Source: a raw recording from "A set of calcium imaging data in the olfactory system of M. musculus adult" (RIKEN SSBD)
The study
In vivo two-photon GCaMP imaging of the adult mouse olfactory system, comparing activity during nasal airflow (natural breathing, artificial sniffing or continuous flow) and during odors at several dilutions.

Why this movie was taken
It is one of a series of odor recordings, not chosen for what it shows, and may be uneventful. A living, tracheotomized mouse is imaged in the olfactory bulb; GCaMP3 (brighter when calcium rises) is in mitral/tufted cells, probably their dendrites in glomeruli (inferred). Odor: propionaldehyde, 1:1000 (inferred from the file name). Artificial sniffing, one cycle per 0.6 s (inferred). Stimulus times were not recorded; onset at about 55 s is inferred from sampled trials of the series, offset unknown. Both panels show the same 509 x 509 µm field. Left: fluorescence (gray), lightly smoothed. Right: dF/F against the 48-53 s mean, blurred: black no change, red +30%, yellow +80%, white +150% or more, blue -25%, cyan -50%. 88 frames, 0.429 s apart, 3-frame running mean, 39.9-77.3 s of an 81 s recording. No motion or bleaching correction; sniffs are not resolved, and fast flicker or banding may be aliasing.

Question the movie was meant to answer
Does the calcium signal change around the time of odor delivery, and if so where, in which direction and for how long?

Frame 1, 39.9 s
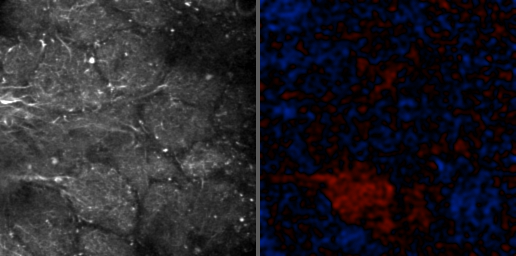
The mitral and tufted cells of this olfactory bulb send apical dendrites into glomeruli, the rounded, finely textured territories separated by dim gaps where periglomerular cells, glia and vessels probably lie. Each glomerulus receives axons from sensory neurons that, as known from other work, express a single odorant receptor type. Their glutamate release depolarizes the dendrites, and calcium enters through voltage-gated channels and NMDA receptors, brightening GCaMP3. Local interneurons can suppress the same dendrites. Airflow alone can also drive this circuit, because many sensory neurons respond to mechanical force. The experiment asks which glomeruli propionaldehyde, a small aldehyde, excites or inhibits on top of artificial sniffing.

About 15 s before the inferred odor onset, the bulb is not uniformly at rest. Dendrites in one large glomerulus hold calcium slightly above their 48-53 s level, by about 8-10% on average. The rise is small but largely respects the glomerular border and continues along a process entering it, which fits shared activity in one glomerular module. A neighbor is weakly raised, another about 5% lowered, and most others lie near reference. Airflow or spontaneous network bursting could probably drive this activity; because the reference comes later, one frame cannot say whether it is rising or decaying.

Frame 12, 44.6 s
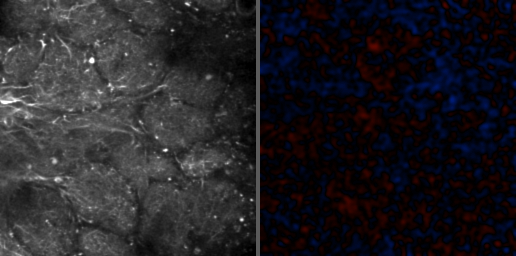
The large glomerulus has ended its small burst: its dendrites fall from about 8-10% above reference to near it by 40.8 s, the process entering it fades too, and no comparable rise returns by 44.6 s. The earlier signal was therefore at or near the end of a transient, not a sustained high state. Calcium entry probably stopped as excitatory drive ended or local inhibition set in, while pumps and exchangers cleared the calcium. GCaMP3 kinetics and frame averaging blur the true speed.

The adjoining glomerulus, weakly raised before, brightens by a few percent at about 41.6 s while the large one stays quiet, then fades within about a second. A glomerulus at the upper edge swings in both directions, about 5% up at 41.2-41.6 s and 5% down at 43.8 s. This suggests that neighboring modules can fluctuate separately, although every change is small. A small glomerulus below the large one stays up to 5% under reference until about 42.9 s, then rejoins it, perhaps as weak suppression lifts. By 44.6 s only faint, patchy differences remain. With odor onset still inferred about 10 s away, these are probably spontaneous or airflow-related fluctuations.

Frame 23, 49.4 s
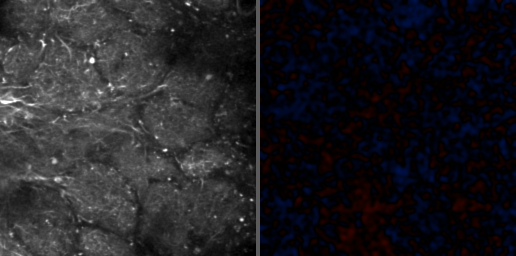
The mitral and tufted cells stay near their reference calcium level, and no glomerulus matches the burst seen at the start; the same large glomerulus only reaches about 4% at 48.9 s. That burst therefore looks like an infrequent event rather than an obligatory response to every sniff, although individual sniffs are not resolved here.

Only weak, glomerulus-sized fluctuations remain, all within about 5% of reference. The upper-edge glomerulus, which swung before, rises at 45.5 s, dips at 46.8 s, rises at 48.1 s and dips again at 49.4 s. The dendrites of a small glomerulus at the lower edge of the field are slightly raised at 45.5 s, lowered at 46.3 s and raised again at 48.5 s. Changing receptor-neuron input and local inhibition could produce this, but slow sampling of a sniff-locked rhythm could too, so I would not count it as a response. The larger glomerulus right of center dips slightly around 46-47 s and again at 48.1 s.

The last frames fall inside the reference window, so their flatness is partly built in. Still, this quiet stretch provides a usable baseline before the inferred odor onset.

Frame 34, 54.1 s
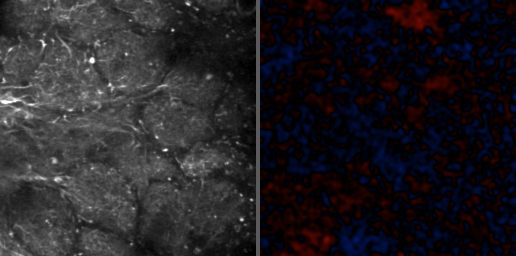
The dendrites of one glomerulus at the upper edge of the field show a small, progressive calcium rise. They sit about 4% below reference at 49.4-49.8 s, cross it by 51.9 s and climb to about 6% by 52.8 s and 8% by 53.7-54.1 s. Because the rise grows over successive frames and stays within glomerular bounds, shared excitatory drive to one module is more likely than flicker. This glomerulus has already swung by about 5% in both directions, so the rise is probably another, somewhat larger, spontaneous or airflow-driven fluctuation.

The large lower-central glomerulus and part of the lower-left one also rise by about 4-5% around 53.7 s, while the small one at the lower edge dips by about 5% and a small left-edge one by about 7%. The lower-edge module fluctuated similarly before, so the dip alone is weak evidence for lateral inhibition. A fainter rise right of center, about 3%, appears near 53 s.

These changes start before the inferred 55 s onset, and frame averaging spreads events by only about 0.4 s. Earlier odor arrival cannot be excluded, but the same module's baseline swings make it unnecessary. Most glomeruli remain near reference, so a propionaldehyde response is not yet established.

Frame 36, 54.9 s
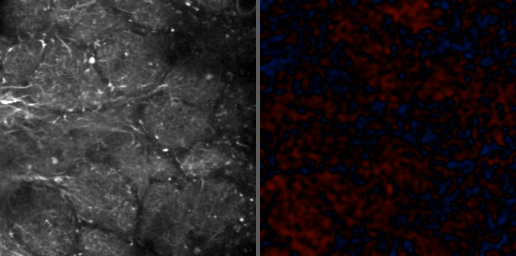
The mitral and tufted cells show a faint calcium rise shared by several glomeruli. In the lower-left glomerulus, the signal spreads from its lower part at 54.1 s to most of the module by 54.9 s, still only about 4-5% above reference. Its right-hand neighbor and patches in the upper center and left of the field also move 2-3% above reference at 54.9 s, while the small lower-edge glomerulus recovers from its dip. That recovery further weakens the case for sustained lateral inhibition.

The upper-edge glomerulus stops climbing and slips from about 8% to 6%, so its early rise was probably a separate transient. The broader increase coincides with the inferred odor onset, but it is no larger than the fluctuations of the preceding 15 s, and two repeat trials with the same odor show no such rise at this moment. Its diffuse spread, crossing glomerular borders, also fits an airflow-related rise, out-of-focus neuropil signal or a small focus shift. One broad, weak frame does not establish an odor response; persistence or growth within particular glomeruli would.

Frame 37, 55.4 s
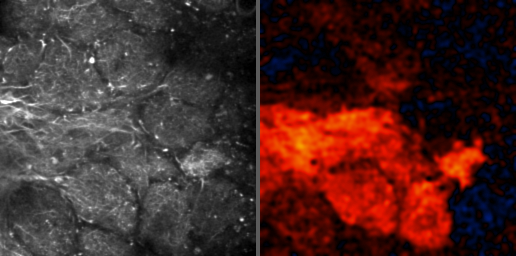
Mitral and tufted cells in a selective group of glomeruli now respond strongly, within one frame of 54.9 s. Calcium jumps to roughly 25-50% above reference in a broad territory at left center, the two glomeruli below it and to their right, and the small bright glomerulus right of center. The borders are sharp, and dendrites and crossing processes brighten in the raw fluorescence, so a focus shift is unlikely. Because each frame is a three-frame average, a sudden step would appear here at about a third of its true size.

The size, synchrony and timing make propionaldehyde the best explanation: receptor neurons tuned to it probably release glutamate onto these modules together, and dendritic depolarization opens calcium channels. The round upper-center glomerulus has barely begun, at about 7%, but its rise strengthens from its upper to its lower part. That gradient suggests the calcium rise began while the image was being scanned down the field, so the upper modules may look late only because they were read first.

The lower-left glomerulus stays only weakly raised, at about 10%, so its 54.1-54.9 s rise was not the leading edge of this response. The lower-right neighbor, scanned alongside responding modules, dips by about 3%; lateral inhibition is possible but unproven.

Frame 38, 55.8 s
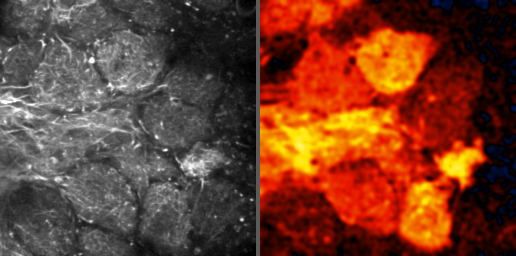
The odor response now appears in a second set of glomeruli while the first looks stronger. Mitral and tufted dendrites in the round upper-center glomerulus jump from about 7% at 55.4 s to about 55%, and their raw fluorescence brightens up to a sharp border. The module to its left reaches roughly 30-35%, tissue at the upper-left edge about 40%, and the glomeruli right of center begin to rise, to about 15%. A small left-edge glomerulus stays near reference, so this is not a general brightness change.

These upper modules lie above the early responders, so line-by-line scanning alone could account for most of their one-frame delay. Lower receptor sensitivity as propionaldehyde builds up, or slower local excitation, is possible but not needed. Two modules lower in the field cannot be explained that way: the lower of the two right of center shares scan lines with the left-center territory, and the lower-right neighbor, still only about 5% up, with the responding glomerulus beside it. Both start truly later.

Among the early responders, the left-center territory, the small bright glomerulus and the left member of the lower-right pair reach about 50-70%, their second step about as large as the first; frame averaging makes one sudden rise look like this. The lower-central glomerulus gains only from 26% to 33%, perhaps from weaker continuing drive or earlier inhibition. The dip in the lower-right neighbor has disappeared, weakening the case for lasting lateral inhibition there.

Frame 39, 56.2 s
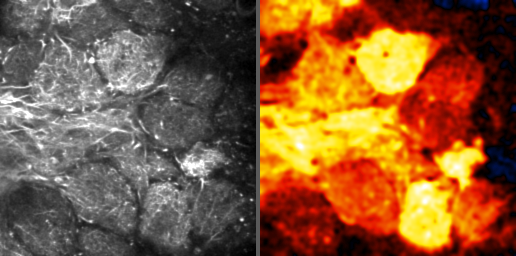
The odor response now includes the lower-right neighbor, the clearest late responder. Its mitral and tufted dendrites, about 5% up at 55.8 s, jump to roughly 40%, and their fine branches emerge in the raw fluorescence. The module beside it, on the same scan lines, responded from 55.4 s, so this delay is biological: excitation arrived later or had to overcome the brief initial dip. The glomeruli right of center also continue up, to about 25-28%.

The upper-center module, left-center territory, small bright glomerulus and the left member of the lower-right pair average about 85-100%, with brighter parts up to 130%. In the left-center territory and small bright glomerulus, the climb since 54.9 s comes in roughly similar steps of 25-36 points, as expected when a three-frame average meets one abrupt rise. Their dendrites probably loaded with calcium within one frame rather than building up over a second.

The lower-central glomerulus, an early responder, reaches only about 40%, and most of that came in its first step: early onset does not predict final strength here. Weaker input or rapid local inhibition could limit it.

A small left-edge glomerulus stays near reference and the lower-left one only weakly raised, so recruitment is broad but still selective.

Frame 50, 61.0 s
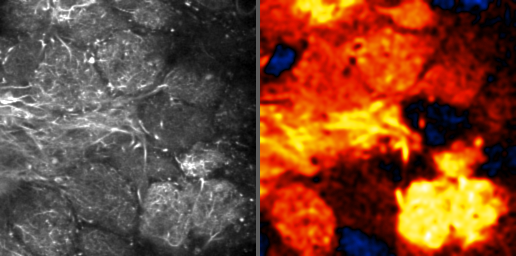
The odor response splits into separate time courses, as mitral and tufted cells in different glomeruli settle into sustained excitation, adaptation or suppression. The lower-right pair of modules reaches 150% or more in many places at 57.1-58.0 s, then declines to roughly 95% and 80%, while the upper-center module peaks at about 125% at 56.7 s and falls to about 45%. Dendrites crossing the left-center territory stay near 80%. The lower-central module drops from about 40% to 14% by 58.8 s and 8% by 61.0 s, so most of its excitation was brief. Receptor adaptation, presynaptic inhibition or local inhibition could set these differences; in other work, glutamate input itself adapts or facilitates differently between glomeruli [PMC8059884].

The lower of the two glomeruli right of center swings from about +20-25% to reference by 57.1 s and 3-5% below it afterward, dimming in raw fluorescence while a process within it remains about 30% raised. The small left-edge and lower-edge modules also end about 7% low. This selective, lasting drop argues against bleaching. It fits interglomerular inhibition or loss of tonic drive; in other work, suppressed mitral and tufted calcium nearly always came with suppressed glutamate input [PMC8059884].

The lower-left module instead climbs slowly after 58 s to about 35%, probably through delayed excitation or disinhibition.

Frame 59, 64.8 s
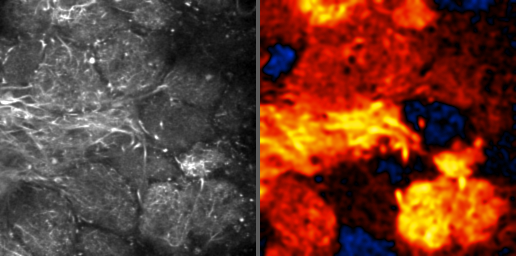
The odor response wanes in some glomeruli while persisting in others, so each module keeps its own excitation-inhibition balance. Mitral and tufted dendrites in the upper-center module fall from about 45% to 22%, fastest between 62.3 and 63.1 s, leaving it barely distinct from its left neighbor. The upper glomerulus right of center also loses over a third of its rise. The lower-right pair, close at 61.0 s, now diverges: the right member drops from about 80% to 45%, the left from 95% to roughly 70%. Dendrites crossing the left-center territory hold near 80%, arguing against uniform bleaching or a simple, synchronous odor offset. Receptor adaptation or presynaptic inhibition, differing between modules, probably contributes.

The suppressed glomerulus right of center becomes more uniformly low, reaching about 5% below reference even as nearby excitation fades, and the process within it stays raised. Its inhibition therefore does not simply track neighboring activity; persistent interneuron firing or lost tonic drive could sustain it. The lower-left module's delayed rise peaked near 38% at about 61.8 s and slips to about 25%.

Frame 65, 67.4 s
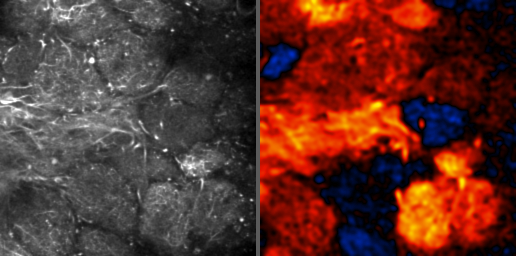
The odor response weakens further, and its most persistent component starts to give way. Mitral and tufted dendrites crossing the left-center territory hold near 80%, with a slight high around 66.1 s, then fall to about 55%, mostly between 67.0 and 67.4 s. The small bright glomerulus right of center drops in the same step, from about 53% to 43%, and the process within the suppressed glomerulus begins to lose its rise. This shared timing suggests common input. The lower-right pair declines more gradually, its left member to about 53% and its right to about 28%. Falling receptor drive, from odor leaving or adaptation, would let calcium clearance win, but one late step cannot establish odor offset.

The lower-central module, briefly excited at onset, slips patchily below reference from about 66.6 s. Its sequence of excitation, return and weak suppression fits delayed local inhibition or reduced tonic drive, although slow bleaching could contribute to so small a dip. The glomerulus suppressed since 57 s deepens to about 9% below reference, so inhibition or lost drive outlasts much of the surrounding excitation. The lower-left module's delayed rise fades to about 17%.

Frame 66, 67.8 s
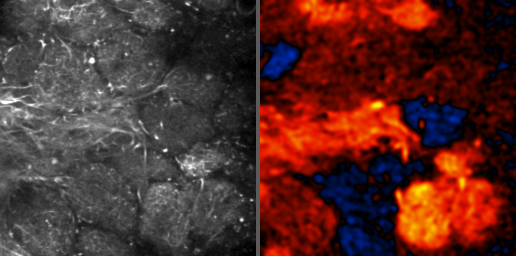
Excitation is withdrawing from several modules together. Mitral and tufted dendrites crossing the left-center territory continue the fall that began after 67.0 s, from about 55% to 42%, and the small bright glomerulus right of center slips from about 43% to 37%. The upper-center module drops from about 19% to 9%, its left neighbor from 16% to 12%, and the left upper-edge glomerulus from 56% to 39%. These upper modules start falling one frame after the left-center ones, the same delay they showed at onset, so scan timing may again separate them. This shared decline makes falling odor drive more plausible than at 67.4 s, although frame averaging could stretch a single step across these frames and offset remains unproven. One short segment at the territory's upper border stays near 70%, so individual processes probably differ in input or calcium clearance.

The lower-right pair and the right upper-edge module barely change, arguing against a global focus or brightness shift. Their receptor neurons may be more sensitive to residual propionaldehyde. The lower-central module's weak suppression becomes more continuous, consistent with inhibition outlasting its brief excitation. The glomerulus suppressed since 57 s stays low, while the process within it fades to about 12%.

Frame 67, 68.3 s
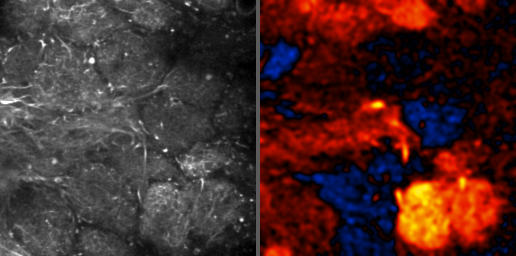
Excitation continues to collapse in the left-center territory while the lower-right pair escapes it. Mitral and tufted dendrites crossing that territory fall from about 42% to 20%, and a few strands at its upper-left edge reach or dip below reference. Three large steps since 67.0 s are what a 3-frame average makes of one abrupt drop, so drive may have stopped suddenly rather than faded. The upper-center module falls to reference or slightly below, in patches. The small bright glomerulus, falling in step with the left-center dendrites since 67.0 s, reaches about 22%. The process inside the suppressed glomerulus also loses its remaining rise, from about 12% to 1%, so it follows these excited modules rather than the glomerulus around it and probably belongs to a cell serving one of them.

The lower-right pair instead rises slightly, its left member from about 51% to 59%, perhaps only by fluctuation. Odor offset remains plausible only if these modules keep responding to residual propionaldehyde; selective inhibition or a sniff-linked drop elsewhere would also fit. Short processes at the territory's upper and right borders stay high, suggesting separate input or slower clearance. The suppressed glomeruli show no clear rebound, so their inhibition or lost drive still outlasts the neighboring excitation.

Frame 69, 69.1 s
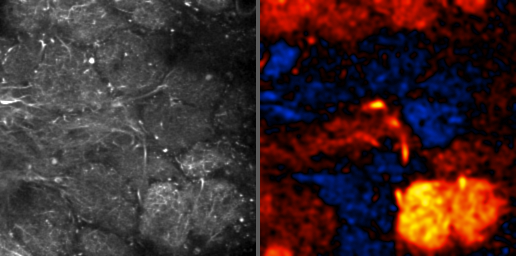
Excitation gives way to a slight undershoot in several modules, while the lower-right pair keeps responding. Mitral and tufted dendrites in the upper-center module slip to about 3% below reference, as does the upper glomerulus right of center, and the upper-center module's left neighbor reaches about -1%. Loss of odor drive could expose lingering inhibition or weaker airflow drive. Bleaching previously masked by excitation could also contribute, though the signal is not uniformly low.

The left-center dendrites fall more slowly now, from about 20% to 10-12%, nearly all of it by 68.7 s. This slowing supports one abrupt loss of drive followed by calcium clearance and GCaMP3 decay. The small bright glomerulus fades to about 15%.

The lower-right pair strengthens slightly instead, its left member to about 65% and its right from about 33% to 42%, continuing the rise noted at 68.3 s. Sustained or renewed receptor input, or relief from inhibition, could explain this, so a simple odor offset remains unproven. The short border processes also stay high, increasingly distinct from the dendrites around them.

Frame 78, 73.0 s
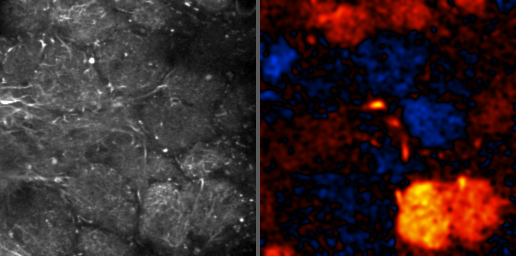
Most modules settle back toward their pre-odor calcium level, while the lower-right pair starts a slow decline. Its left member peaks near 65-67% around 70.0-70.4 s and eases to about 55%, while the right falls from about 45% to 30%. The rise noted since 68.3 s was therefore brief, and their receptor neurons may be slowly losing residual odor drive or adapting.

Mitral and tufted dendrites in the left-center territory drift down to about 4-5%, and the small bright and lower-left glomeruli come within a few percent of reference, consistent with calcium clearance after drive has stopped. The lower-central module's suppression is deepest, about 6-8%, around 69.6-70.9 s, then mostly lifts by 73.0 s. Bleaching would not reverse, so fading local inhibition or returning tonic drive fits better.

The upper glomerulus right of center also recovers, yet its lower neighbor, suppressed since 57 s, stays about 9% low, as do the upper-center module, by about 5%, and a small left-edge one, by about 13%. Recovery from inhibition thus also differs by module. Border processes remain high, though the lower one weakens.

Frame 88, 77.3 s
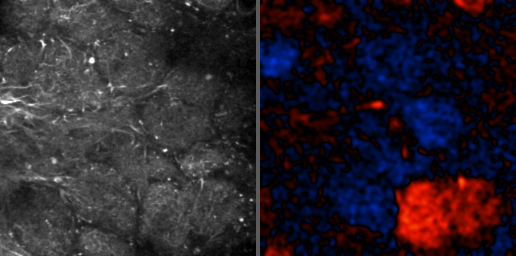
The longest-lasting odor response is now running down, as the mitral and tufted dendrites of the lower-right pair lose calcium. Its left member falls gradually from about 55% to 40% by 76.4 s, then faster to about 26% by 77.3 s; its right member drops from about 31% to 13%. The upper-edge modules lose most of their remaining rise between 74.3 and 77.3 s, and the border processes weaken too. Receptor drive is probably ending as residual odor clears or receptors adapt, module by module.

The long-suppressed glomerulus right of center deepens slightly, to about 11% below reference, before easing to 9%, and the small left-edge one stays about 13% down. The lower-central module returns near reference around 76.4 s, then dips again to about -8%, so its earlier recovery was not stable. Weak lowering now extends across much of the upper and central field, but the lower-left, small bright and lower-edge modules end near reference, so bleaching alone cannot explain it; lingering inhibition or reduced drive could.

Propionaldehyde thus probably left some modules excited for over 20 s, others only briefly, and a few suppressed; the recording ends before full recovery.

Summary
Mitral and tufted cells gather receptor-neuron input in glomeruli, where dendritic calcium reflects glutamate drive against local inhibition. Before the odor, activity was weak and local: the lower-central glomerulus was only 8-10% above reference at 39.9 s and quiet by 40.8 s, and an upper-edge glomerulus swung by 5-8%. At 55.4 s several glomeruli jumped together. The upper modules followed at 55.8 s, a delay that line-by-line scanning could largely explain; the right member of the lower-right pair was truly later, rising mainly from 56.2 s. The lower-right pair reached 150% or more in places at 57-58 s. Modules then diverged. The upper-center module adapted early, and the lower-central one lost two thirds of its rise by 58.8 s and later dipped below reference. The lower-left one climbed late, to about 35% after 58 s. The left-center dendrites held near 80% until about 66-67 s, then dropped abruptly. The lower-right pair was still about 26% and 13% up at 77.3 s. A glomerulus right of center, excited for about a second, was 3-11% below reference from 57.5 s onward. Receptor adaptation, presynaptic inhibition and interneurons could set these differences; in other work much of this diversity was already present in glutamate input [PMC8059884]. The movie does not separate them.

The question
Yes: calcium changes strongly around the inferred odor onset, and two repeat trials show nearly the same pattern and timing. Most glomeruli rise from 55.4 s, led by the left-center territory, the small bright glomerulus, the lower-central module and the left lower-right module, with more recruited through 56.2 s. The increase lasts mainly 2-3 s in the lower-central module, about 12 s in the left-center dendrites and over 20 s in the lower-right pair. The glomerulus right of center and a small left-edge one fall, as the 61.0, 67.8 and 77.3 s frames show, against the near-flat 54.9 s frame. The movie answers where and in which direction clearly, but duration and cause only partly: stimulus times are unrecorded, there is no blank-air trial, and recording ends before full recovery. Late, weak decreases may include some bleaching.

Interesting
1. The lower-central glomerulus responds only briefly and then dips, here and in both repeats. Its baseline drive, perhaps from airflow, may be suppressed by odor-activated interneurons, or its receptor input may fall. Its small pre-odor burst is probably unrelated, since a repeat without one shows the same sequence. The sequence is fairly certain, the cause a guess. Trials with sniffing stopped, blank air, glutamate imaging and local GABA-receptor block would test it.

2. A process within the suppressed glomerulus right of center stays about 30% raised from 57 s, then loses its rise between 67.0 and 68.3 s together with the left-center dendrites and the small bright glomerulus. It probably belongs to a cell serving one of these modules and merely passing through. The contrast and shared timing are clear, its identity is not. Volume imaging with sparse labeling could trace it.

3. The left-center dendrites lose calcium abruptly after 67.0 s, while the lower-right pair briefly strengthens, to about 65% and 45%. The pair outlasts the others in both repeats, but the brief strengthening is clear in only one. Odor may have ended, with the pair's receptors responding to residual propionaldehyde or the pair released from inhibition. The divergence is clear, the cause uncertain. Recorded valve and odor traces, a dilution series and receptor-terminal imaging would help separate these.

